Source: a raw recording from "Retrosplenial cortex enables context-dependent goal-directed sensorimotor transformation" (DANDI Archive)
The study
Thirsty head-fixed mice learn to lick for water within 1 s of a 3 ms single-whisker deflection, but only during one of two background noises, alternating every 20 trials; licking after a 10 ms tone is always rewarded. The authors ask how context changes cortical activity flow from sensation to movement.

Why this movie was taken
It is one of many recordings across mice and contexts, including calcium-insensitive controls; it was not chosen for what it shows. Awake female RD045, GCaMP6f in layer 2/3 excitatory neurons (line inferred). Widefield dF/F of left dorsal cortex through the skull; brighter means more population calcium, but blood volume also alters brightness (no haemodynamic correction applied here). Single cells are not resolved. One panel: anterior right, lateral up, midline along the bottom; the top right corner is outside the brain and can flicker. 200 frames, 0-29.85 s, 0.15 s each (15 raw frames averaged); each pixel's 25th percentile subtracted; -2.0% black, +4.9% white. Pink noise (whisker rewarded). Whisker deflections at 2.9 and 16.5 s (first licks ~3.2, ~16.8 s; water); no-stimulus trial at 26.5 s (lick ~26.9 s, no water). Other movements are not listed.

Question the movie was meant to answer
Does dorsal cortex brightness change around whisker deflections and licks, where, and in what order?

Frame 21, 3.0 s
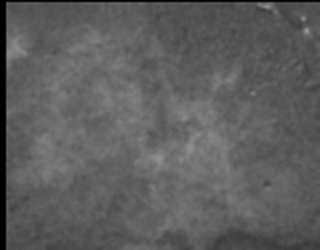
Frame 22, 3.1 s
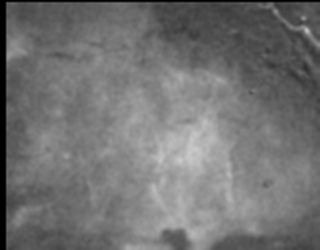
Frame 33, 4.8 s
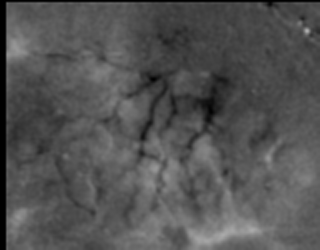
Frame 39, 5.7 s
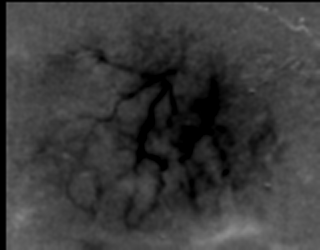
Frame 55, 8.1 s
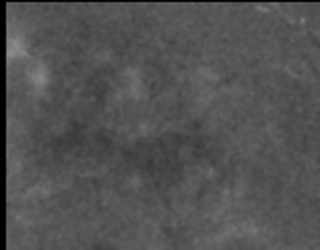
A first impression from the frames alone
The core leads and the surrounding and posterior cortex peak later in touch, untriggered and unrewarded-lick episodes. Seen: the core peaks before whisker somatosensory cortex at 3.5-4.4 s; the core peaks at 13.5 s and posterior cortex at 14.0-14.1 s; the core plateaus at 26.7-26.9 s and a wider arc peaks at 27.2-27.3 s. The shared order, whatever the trigger, suggests a stereotyped centre-to-surround sequence, perhaps movement followed by reafference or arousal. Caveat: early blood inflow could cut short the core signal and make it seem to peak first. The second trial fits less well, since the core and posterior cortex peak together at 18.0 s.

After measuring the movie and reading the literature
Later surround peaks: no fixed centre-outward cortical order
In one mouse's recording the bright face-movement area peaked before whisker cortex in 5 of 7 episodes, but the two started brightening within about a frame of each other in 5 of 7, and four other recordings showed no consistent order.

The tests that would settle this claim, blood correction, full-rate onsets and movement video, cannot be run on these files. Those that can do not support it.

When this thirsty mouse licked, and in several unlisted episodes, much of left dorsal cortex brightened, most strongly in a compact core beside tongue/jaw somatosensory cortex. The reader proposed that this core leads and the surround follows in a shared order.

Part of the description is there. In touch 1 the core tops out around 3.6 s and whisker S1/S2 at 4.2-4.35 s; at 13.5 s the core precedes whisker and posterior cortex by 0.45-0.6 s; after the unrewarded lick a wider ring peaks at 27.15-27.3 s, after the core's plateau. But far posterior cortex peaks before the core in touch 1, medial cortex peaks with it at 13.5 s, and the 11.1 s episode runs posterior-first. Whisker S1 peaks later in 5 of 7 core rises, which chance could give (p = 0.22). Some lags vanish when the core region is moved slightly; touch 1's does not.

Peak order is not starting order. Whisker S1 reaches half-rise within 0.15 s of the core in 5 of 7 rises, and motor areas in 7 of 7. Against this, posterior cortex crosses a small fixed threshold after the core in 6 of 7, a measure that favours the larger signal, and 0.15 s frames cannot resolve faster order. In both touches whisker S1 rises, sags and rises again, the touch 2 sag coinciding with growing tissue displacement. This shape is not general: 2 of 7 rises here and 4 of 29 elsewhere.

Blood inflow probably trims the core in touch 1, where vessel contrast falls with it. Visible vessels had not darkened at 13.5 or 27 s, but diffuse blood changes remain possible, and the tdTomato control shows several-percent regional changes without calcium.

The order does not generalise. In four other GCaMP movies whisker S1 peaks later, tied or earlier than the core 8, 7 and 11 times; posterior cortex leans later, 12, 6 and 6 (p = 0.24).

Conclusion: widespread lick/movement brightening starting within about a frame, with varied time courses and optical distortion; its cause is untested. Widespread lick-related activity is established with blood correction (PMC8186564). The source paper examines the first 120 ms and, in text and captions read, does not report this order. Nothing new is established; one weak lead is a late posterior or whisker peak in some bouts.

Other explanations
1. Early blood inflow truncates the core (reader's caveat). Contributor about 40%, whole story about 10%. For: in touch 1 the core falls 4.7 to 3.4% between 3.75 and 4.2 s while vessel contrast falls 0.15 to 0.02, then vessels go dark over the core. Against: at 13.5 s the core falls 3.8 to 1.4% by 14.1 s while vessel contrast stays flat (+0.02 to +0.07), and it is not falling at 26.85-27.3 s. Diffuse capillary blood changes cannot be excluded with one wavelength.

2. Stereotyped centre-to-surround neural sequence. About 7%. For: wS1 peaks later in 5 of 7 main rises; touch 1 lag robust to ROI; posterior crosses 0.5% after the core in 6 of 7. Against: half-rise synchrony, reversal, p = 0.22, 8/7/11 in other movies.

3. Movement/illumination artefact alone. About 10%. For: embossed vessels and dark lateral corner during licks; the tdTomato control shows several-percent changes, medial/posterior up and lateral/anterior dark. Against: that dark-edge pattern differs from the compact core; different mouse and window.

4. Reafferent, post-lick or arousal activity in posterior/whisker cortex. About 15% as a component. For: in rec_16214657 a bright posterior patch follows the tone by about 3 s while vessels over the core are dark (frames 108-112). Against: inconsistent; no face, whisker or pupil traces here.

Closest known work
Nearest opened: PMC8186564 (passages). Haemodynamically corrected (405 nm) widefield: licking gives a global action-related increase, strongest in anterior primary/secondary motor cortex, following body movement before lick detection. Same: near-global lick/movement activity with a regional maximum. Differs: visual task, averages, no core-to-surround claim. Left as new here: nothing established; only the late-peak lead.

PMC8285666 (passages): same laboratory. wS1, then wS2, wM1, wM2, ALM, with early orofacial suppression; spiking excitation rapidly covers all recorded regions after the auditory (lick) cue; positive intrinsic signals in midline/frontal regions of tdTomato mice. Differs: delayed task, averages.

PMC4915810 (abstract only): long-lasting biphasic depolarization in S1 projection neurons of good performers; possible kin of the late wS1 hump, no area map.

PMC12119086 (passages): GFP (calcium-insensitive) changes about 1% at locomotion onset, regionally heterogeneous; supports caution.

PMC7332290 (passages): reflectance-corrected lick-task mesoscale maps; no matching order in passages read.

PMC13313688: source, above.

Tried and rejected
- General two-hump explanation: tested and narrowed; 2 of 7 main, 4 of 29 elsewhere.
- Core/wS1/global-peak alignment (output truncated): main-movie median wS1 half-rise lag +0.05 s, peak lag +0.23 s; median wS1 peak lag 0 in each other GCaMP movie when aligned to core peaks.
- Displacement as full cause: correlations weak.
- Blood inflow as full cause: not matched by vessel contrast at 13.5 and 27 s; the same measure detects the clear darkenings after touches 1 and 2.
- Display clipping: blurs the touch 1 core peak but ends by 4.05 s, so cannot make the 4.2-4.35 s whisker peaks later.
- Processing: 15-frame averaging hides order below 0.15 s, so it can manufacture apparent simultaneity but not 0.45-0.75 s lags. The per-pixel 25th-percentile offset does not change timing. No motion or haemodynamic correction can shift peaks. The clip is a 30 s excerpt with 7 rises.
- A check failed on a syntax error; a check output was truncated, totals rerun in a check.
- Limits: rises overlap and are not independent, so sign tests are only guides; ROIs are approximate and some lags depend on them.

